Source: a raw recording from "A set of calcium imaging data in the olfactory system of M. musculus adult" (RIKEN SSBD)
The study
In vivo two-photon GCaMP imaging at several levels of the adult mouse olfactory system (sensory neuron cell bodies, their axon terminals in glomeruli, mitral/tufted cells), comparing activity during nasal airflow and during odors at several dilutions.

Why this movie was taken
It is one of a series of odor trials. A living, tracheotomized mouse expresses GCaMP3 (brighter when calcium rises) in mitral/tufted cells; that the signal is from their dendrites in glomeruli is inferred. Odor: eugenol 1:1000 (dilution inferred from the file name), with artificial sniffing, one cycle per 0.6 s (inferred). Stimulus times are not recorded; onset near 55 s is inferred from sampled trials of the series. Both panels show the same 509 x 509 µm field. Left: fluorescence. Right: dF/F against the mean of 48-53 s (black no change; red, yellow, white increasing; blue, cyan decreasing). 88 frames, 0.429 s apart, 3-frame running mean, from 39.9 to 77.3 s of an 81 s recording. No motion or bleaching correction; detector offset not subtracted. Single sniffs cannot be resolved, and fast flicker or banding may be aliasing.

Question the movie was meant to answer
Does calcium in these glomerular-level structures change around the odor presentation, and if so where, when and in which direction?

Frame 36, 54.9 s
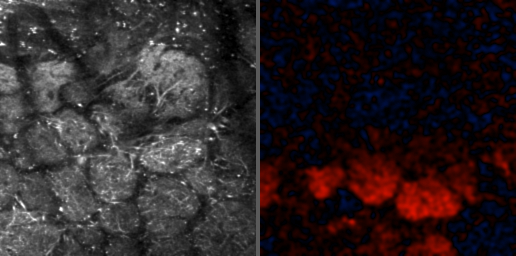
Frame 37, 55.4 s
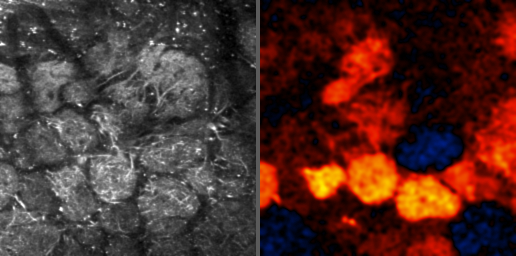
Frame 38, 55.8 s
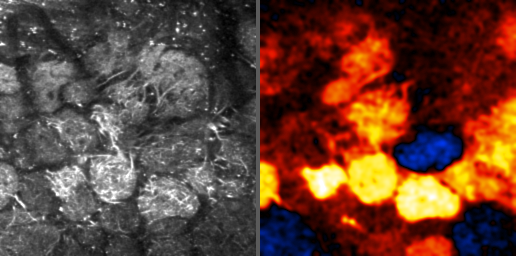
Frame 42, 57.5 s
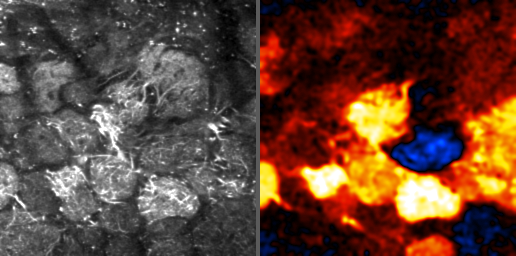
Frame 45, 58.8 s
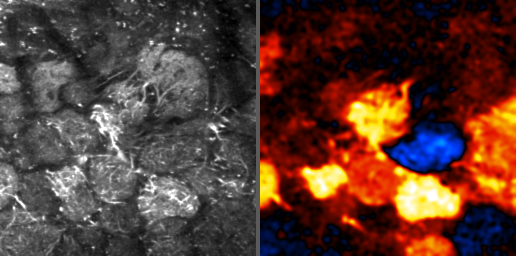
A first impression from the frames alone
One glomerulus responds in two bouts: strong at onset, faded during odor, then a large sustained response after the general offset. Seen: calcium jumps at 54.9-55.8 s to about 115%, falls below 40% by 58.8 s while neighbours stay high, then climbs across the whole territory from 67.8 s to about 80% as the others collapse. It is still there at 77.3 s and swings at the aliased sniff period. Earlier notes report the same pattern in two further eugenol trials. Inference: a high-affinity receptor type could be driven into adaptation or depolarization block at plateau concentration and fire only on the two flanks, where concentration passes through its working range. A short rising flank and a slow washout tail would explain a bout of about 2 s followed by one of more than 9 s. Release from inhibition or recurrent dendritic excitation could also contribute, but the continuing sniff rhythm favours sensory input.

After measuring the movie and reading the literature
One glomerulus fades during odor, returns afterwards
In 3 of 3 eugenol trials from one mouse, one glomerulus (a single smell-processing unit) in the olfactory bulb brightens strongly at odor onset, loses most of that signal within about four seconds while the odor stays on, then brightens again about one second after its neighbours shut off and stays bright, pulsing with the sniffs, to the end of the excerpt; none of 15 other regions measured did this.

What could not be tested comes first: no other dilution, blank-air trial, concentration measurement or axon recording was available, so the cause of this pattern is open.

The pattern itself is firm. In 3 of 3 eugenol trials from one mouse, the mitral/tufted dendrites of one glomerulus brighten at odor onset to a dF/F of about 1.0-1.2, and drop to 0.2-0.4 by about 59-60 s with the odor still on. When the general response ends at 67.5-67.7 s the signal dips, then half-rises 0.8-1.0 s later to about 0.6-0.75, where it stays until the excerpt ends. Of 16 regions measured, only this one returns strongly; the next largest late signal is 0.10-0.14. The same fine branches light up in both bouts (map correlation 0.81-0.93). Drift is at most 0.3 pixel, and neither the three-frame averaging nor the baseline division can make a bout of at least 8.6 s.

Two parts of the first reading need narrowing. Fading during odor is not special: two weaker responders fade more completely and never return, and one strong neighbour falls to under half. And the glomerulus is not shown to be silent at the trough. Depending on how much stray light is removed, it sits between -2 and +28% of rest, and it still follows the sniffs.

The late bout swings with the 0.600 s sniff, two to three times more in absolute size than before odor, at the resting phase within 7 degrees. Something delivered by each sniff paces it, which argues against a purely internal rebound. But the swing as a fraction of the signal is about the same as before odor (0.032-0.035 against 0.020-0.031), and its phase is the resting one rather than the one during odor. Those two facts count against residual eugenol and for ordinary airflow drive at higher gain.

I still slightly favour a concentration response that is reduced at plateau and restored by residual vapour (45%), against raised gain to airflow (35%). Whether the reduction lies in sensory neurons or bulbar inhibition is unresolved: the adjacent suppressed glomerulus changes at about the same times, but in inconsistent order across trials. The receptor-block idea is neither supported nor refuted.

The source paper was not found, and Fig. S4A-S4B may plot these trials. The nearest paper opened, PMC11908152, describes glomeruli whose output rises then falls with concentration. PMC8059884 describes strongly adapting input, and PMC3578271 OFF responses in single cells. What remains new is the whole sequence in one glomerulus: one unit, one animal, repeatable. A dilution series with axon imaging and blank air would decide it.

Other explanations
1. Airflow-driven input at raised gain after odor (release from inhibition, or other post-odor rise in excitability), no residual odor: about 35%. For: phase equals baseline and fractional modulation unchanged in 3 of 3; suppressed neighbour recovers at about the same time and slightly overshoots (0.04-0.07). Against: that overshoot is about a tenth of G0's; a flat rebound of at least 8.6 s is unusual (inference); recovery order is inconsistent between trials.
2. Intrinsic rebound or recurrent dendritic excitation without sensory pacing: about 8%. Against: sniff-locked throughout. Not excluded as an added component.
3. Depolarization block in the mitral/tufted cells: about 7%. For: a soma-like spot at the edge (x139, y169) stays at 0.63-0.64 dF/F during the trough, and trough sniff modulation persists. Against: neuropil calcium falls well below the onset level, where block should keep it high (inference). The spot's membership of G0 is unproven and it is slow.
4. Imaging or processing artefact for the return: under 3%. Against: checks. Stray light does contribute to the trough level.

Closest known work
Nearest opened: PMC11908152 (passages read): mitral/tufted glomeruli in awake mice whose response rises then falls with concentration; the model needs interglomerular inhibition and places most in high-affinity inputs. Same: non-monotonic output, if that is the cause here. Different: separate concentrations, not two bouts in one trial; 'offset', 'rebound' and 'after odor' found nothing; its authors say the drop is not rapid adaptation, whereas G0 fades over seconds.
PMC8059884 (passages read): glutamate input to mitral/tufted dendrites; sustained at low and highly adapting at higher concentration in many glomeruli; some increases return slowly after offset. Different: no glomerulus in the passages read fades and then returns at offset.
PMC3578271 (passages read): OFF responses in mouse juxtaglomerular neurons locked to odor offset; transient, single cells.
PMC3610170 (passages read): apparent offset responses in awake mice from sniff bursts; sniffing here is machine-driven (inferred).
PMC8127944 (passages read): notes that inhibition can induce excitatory rebound in tufted cells.
PMC5890244 (passages read): sister cells of M72, first sniff only.
Not opened: Lecoq et al. 2009 (title in a check, refused); Patterson et al. 2013 (cited in a check, not found).
What is left as new: the whole ON, fade, sustained-return sequence in one glomerulus's mitral/tufted dendrites.

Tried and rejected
- Motion, saturation, repeated frames: negligible.
- Running mean, dF/F baseline, blur and excerpt: a 3-frame mean smears about 1 s, so it softens the edges and cannot create a bout of at least 8.6 s. The return is also in the gray panel, which uses no baseline. The excerpt hides when the bout ends. Blur and stray light do alter the trough. The 16 regions were placed by eye, so 15 is not a census.
- 'Nearly silent during odor' (my first draft): withdrawn; corrected trough ranges from -2 to +28% and sniff modulation persists.
- 'Neighbours keep two thirds': withdrawn; some do, others fade as much as G0 or more.
- Plateau phase shift as stray light (first draft): weakened; the surround's swing is only 0.011-0.012 of F0.
- Suppressed neighbour as a timing key: inconclusive, order differs between trials.
- Different dendrites for the second bout: not supported.
- Second glomerulus of the kind: a screen of the three-trial mean found only this area.
- Trial-to-trial build-up of resting brightness: none seen (0.272/0.280/0.273), but contrast may be set per movie.

